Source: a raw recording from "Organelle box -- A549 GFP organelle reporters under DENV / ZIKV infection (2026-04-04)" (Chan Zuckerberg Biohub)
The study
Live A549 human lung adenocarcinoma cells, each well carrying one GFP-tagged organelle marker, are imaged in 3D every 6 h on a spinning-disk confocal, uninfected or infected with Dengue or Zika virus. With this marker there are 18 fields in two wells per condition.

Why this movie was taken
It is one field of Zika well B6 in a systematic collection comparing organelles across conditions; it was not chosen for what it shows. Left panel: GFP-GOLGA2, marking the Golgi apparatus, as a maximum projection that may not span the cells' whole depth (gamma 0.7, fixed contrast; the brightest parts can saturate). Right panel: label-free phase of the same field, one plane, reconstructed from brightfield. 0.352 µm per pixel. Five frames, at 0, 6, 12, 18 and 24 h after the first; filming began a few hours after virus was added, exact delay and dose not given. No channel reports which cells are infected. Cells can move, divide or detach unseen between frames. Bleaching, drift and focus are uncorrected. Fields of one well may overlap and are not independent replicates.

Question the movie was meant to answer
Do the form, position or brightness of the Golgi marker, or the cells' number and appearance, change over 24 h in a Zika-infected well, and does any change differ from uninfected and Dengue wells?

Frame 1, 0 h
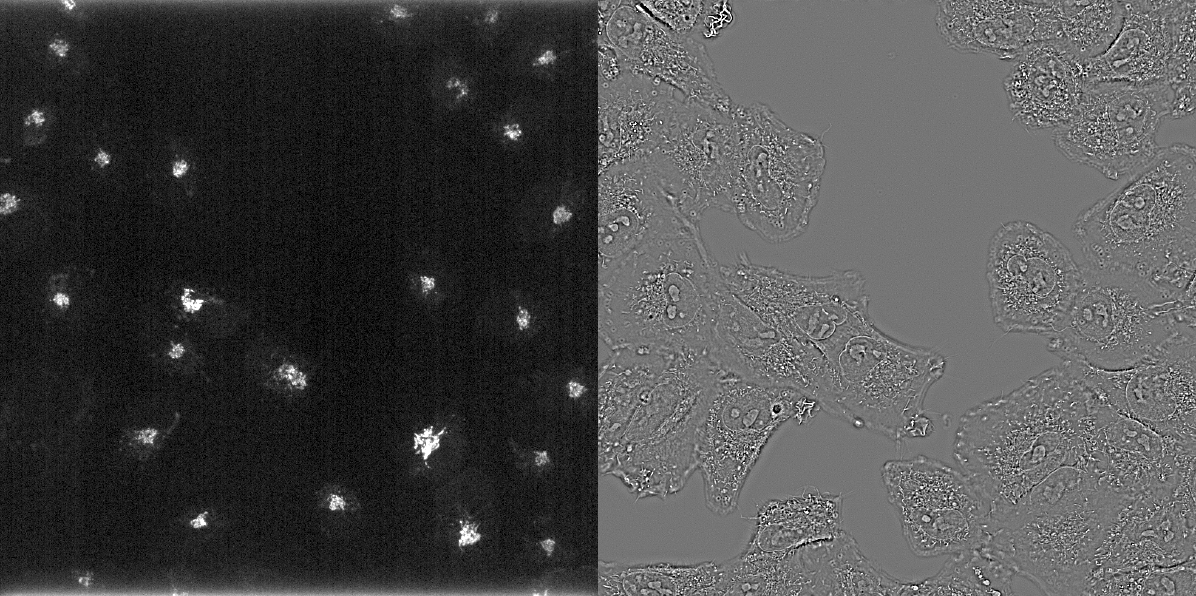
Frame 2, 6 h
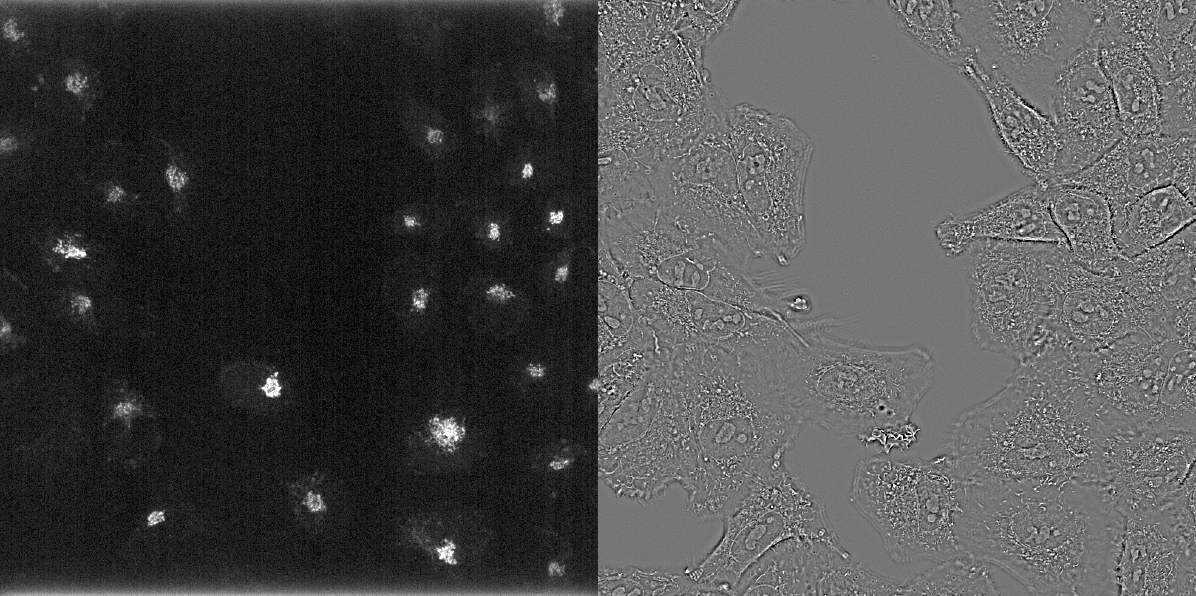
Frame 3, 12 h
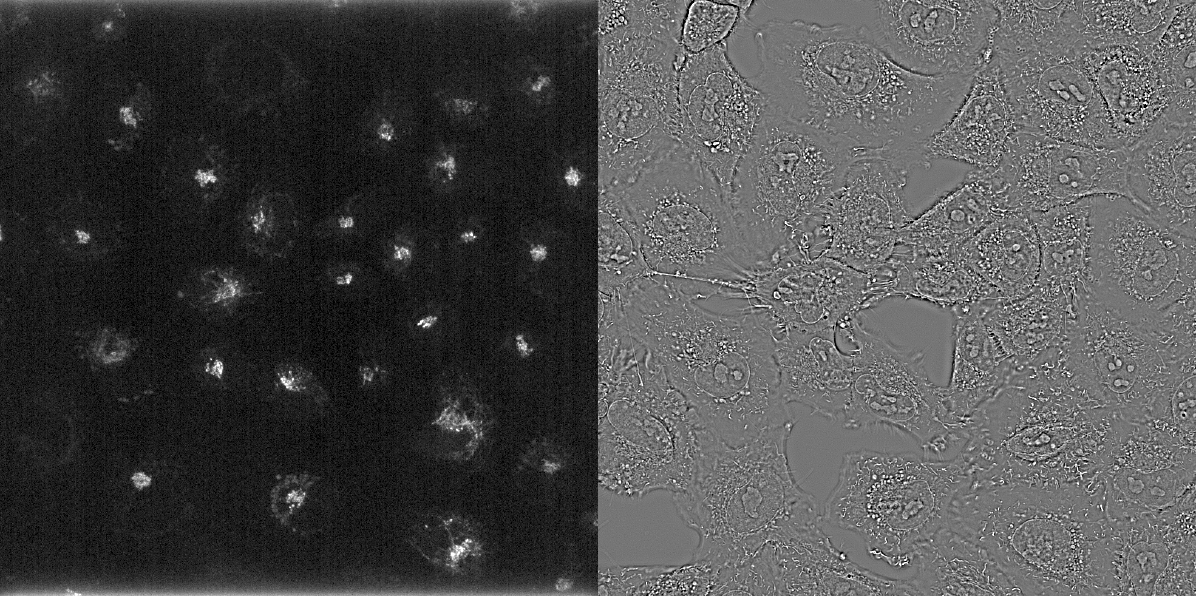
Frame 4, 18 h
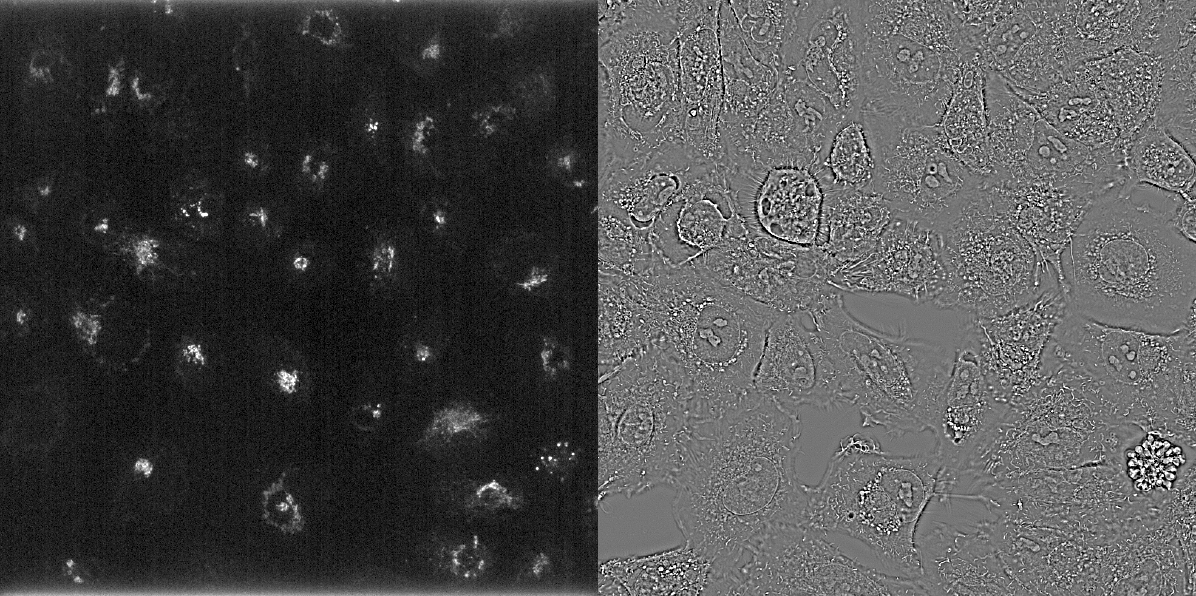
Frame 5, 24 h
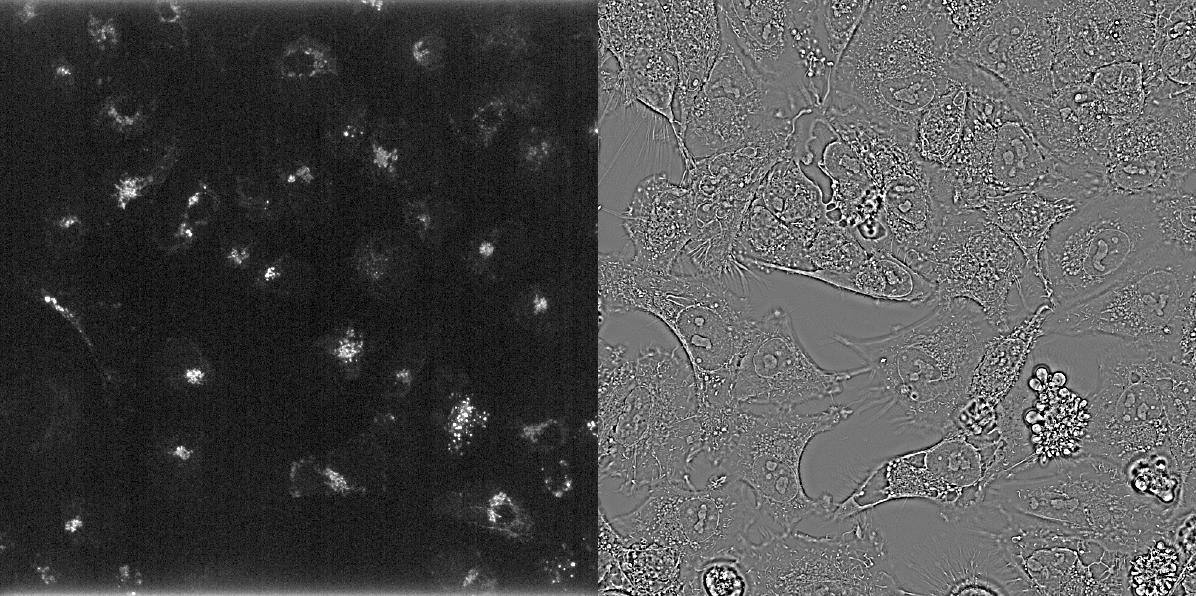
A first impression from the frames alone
A two-part Golgi persists: a bright central core plus a separate, dimmer rim bordering a granular area beside the nucleus. Seen: at 12 and 18 h a dim, fairly even GOLGA2 rim surrounds a brighter core and follows phase-dense granules. At 24 h, in what is probably the same cell, now narrower, a dim arc lies well away from an elongated bright cluster. Inference: two membrane populations may coexist, central stacks and a displaced peripheral pool, perhaps around a viral ER compartment. The lasting gap between the parts would then argue against a single ring seen from an unusual angle. The rim could instead be lysosomal or other granule autofluorescence, or GOLGA2 on intermediate-compartment membranes.

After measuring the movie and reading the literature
Golgi marker splits into core and rim
In one cell of a Zika-treated well, a compact Golgi signal became a bright core with a dimmer rim over a ring of granules by 12-18 hours, resembling the published picture of Golgi inside and around a Zika virus factory, although neither infection nor a factory was shown here.

The tests that would settle this finding, a viral marker, an ER marker, the z-stack and a GFP-free cell, cannot be run on these files. What follows is shown in one cell; its cause is inferred.

In that cell the Golgi marker really does change from one compact mass into two parts. By 12 and 18 h a dim rim lies about 7 µm from a bright core with a dark gap between: rim 0.09-0.10 of full scale, gap 0.03 and then 0.01. At 24 h, in what is probably the same cell, a short dim arc lies about 17 µm away. The dim share goes from 29% to 60%, then back to 44%. Noise, saturation and display cannot make this. A maximum projection can lay a rim at one depth around a core at another, and could hide or create contact between them, but it cannot create a dark gap. At 12 and 18 h the parts are joined on the nuclear side at a low threshold, so 'separate' is too strong before 24 h.

Is it special to the Zika wells? The near arc may be: 17 of 241 Zika, 3 of 75 Dengue and 1 of 115 uninfected cell-frames at 12-24 h. So may a general outward shift: a dim share of at least 0.55 in 86 of 241, 7 of 75 and 8 of 115. These counts are not independent, cover three Zika and two uninfected fields, and include ordinary fragmentation. The flagged cell's dim share is not extreme in its own field. The distant 24 h arc is not special: such arcs occur in 27 of 241 Zika and 14 of 115 uninfected cell-frames. The lasting gap therefore does not by itself exclude a single ring. No other opened movie has an equally clear core and rim.

The rim follows a ring of phase-dense granules at 12-24 h, but dim marker over granules is common in uninfected cells too, 73 of 115, and the match fails for single granules. The rim could be Golgi, a weak marker pool among granules, or partly autofluorescence. Uninfected cells without a bright Golgi are dimmer than the rim, though they are not a true GFP-free control.

The layout has a close precedent: in fixed Zika-infected astrocytoma cells, GM130, the same protein, lies at the core and on the surface of a toroidal virus factory, with the nucleus bent beside it (PMC8699624; repeated in PMC13517270). The first reader's idea is thus plausible, at about 50%, and essentially in print. What is left is a live sequence in one A549 cell and an untested granule link, of modest interest.

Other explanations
1. A weak GFP-GOLGA2 pool on or among endolysosome-like granules, present in ordinary cells and merely swept into a ring (about 30% as the whole rim; may coexist with the main explanation). FOR: dim signal follows granularity in uninfected cells too, 73/115 cell-frames (images). AGAINST: the cell's dim share doubles, 0.29 to 0.60; single-granule match weak.
2. Granule autofluorescence (about 10%). FOR: 7 of 7 uninfected cells viewed without a bright Golgi have some dim signal; dim level does not track core brightness. AGAINST: their 99th percentiles are 0.022-0.060, below the rim's 0.09-0.10. Coreless cells in Zika wells reach more (0.033-0.214, some contaminated by neighbours or field edge). Not a true GFP-free control.
3. One ribbon seen obliquely, or ordinary variation (about 10%). FOR: connected at 12 and 18 h; projection; far arcs equally common in uninfected cells, 14/115, so the 24 h gap alone does not exclude this. AGAINST: near arcs of 172-202 deg exceed the uninfected maximum of 98 deg.
4. Display, saturation or noise: rejected (<1%).

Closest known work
Nearest: PMC8699624 (opened). In SNB19 astrocytoma cells 24 h after Zika infection, GM130 staining shows Golgi at the core and/or surface of an ER-derived viroplasm, toroidal in 60% of infected cells; the Fig. 3g' caption marks both places (figure not seen). Same marker protein, virus, two-part layout and nuclear indentation. Differs: fixed and with infected cells identified; here live A549, infection unknown. Left as new: only the live order of events in one cell and the rim's overlap with phase granules (no granule link in the passages read).
PMC13517270 (opened): Golgi on the surface and/or at the core in Zika-infected cells; similar structures with NS3 alone.
PMC10754076 (opened for keywords): live ER concentration into perinuclear replication compartments; no core and rim of Golgi in the passages found.
PMC8648732 (opened): GM130 expanded or fuzzy in Dengue/Zika infection; no core-rim layout in the passages read.
PMC8435300 (not opened, abstract): Zika factories with Golgi barely visible by EM.

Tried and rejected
Fine-scale granule-to-GFP correlation about 0.15: co-residence on single granules not shown. The first arc detector counted neighbours, dying cells and whole rings and was replaced by a stricter one, which still picks some fragmented Golgi and cannot see the 24 h arc, which lies beyond its 32 px. A wider detector for that arc found no excess in Zika fields, so my earlier use of the 24 h gap as evidence was dropped. Coreless cells as an autofluorescence control are imperfect. Whole Golgi rings in uninfected fields are not core plus rim.

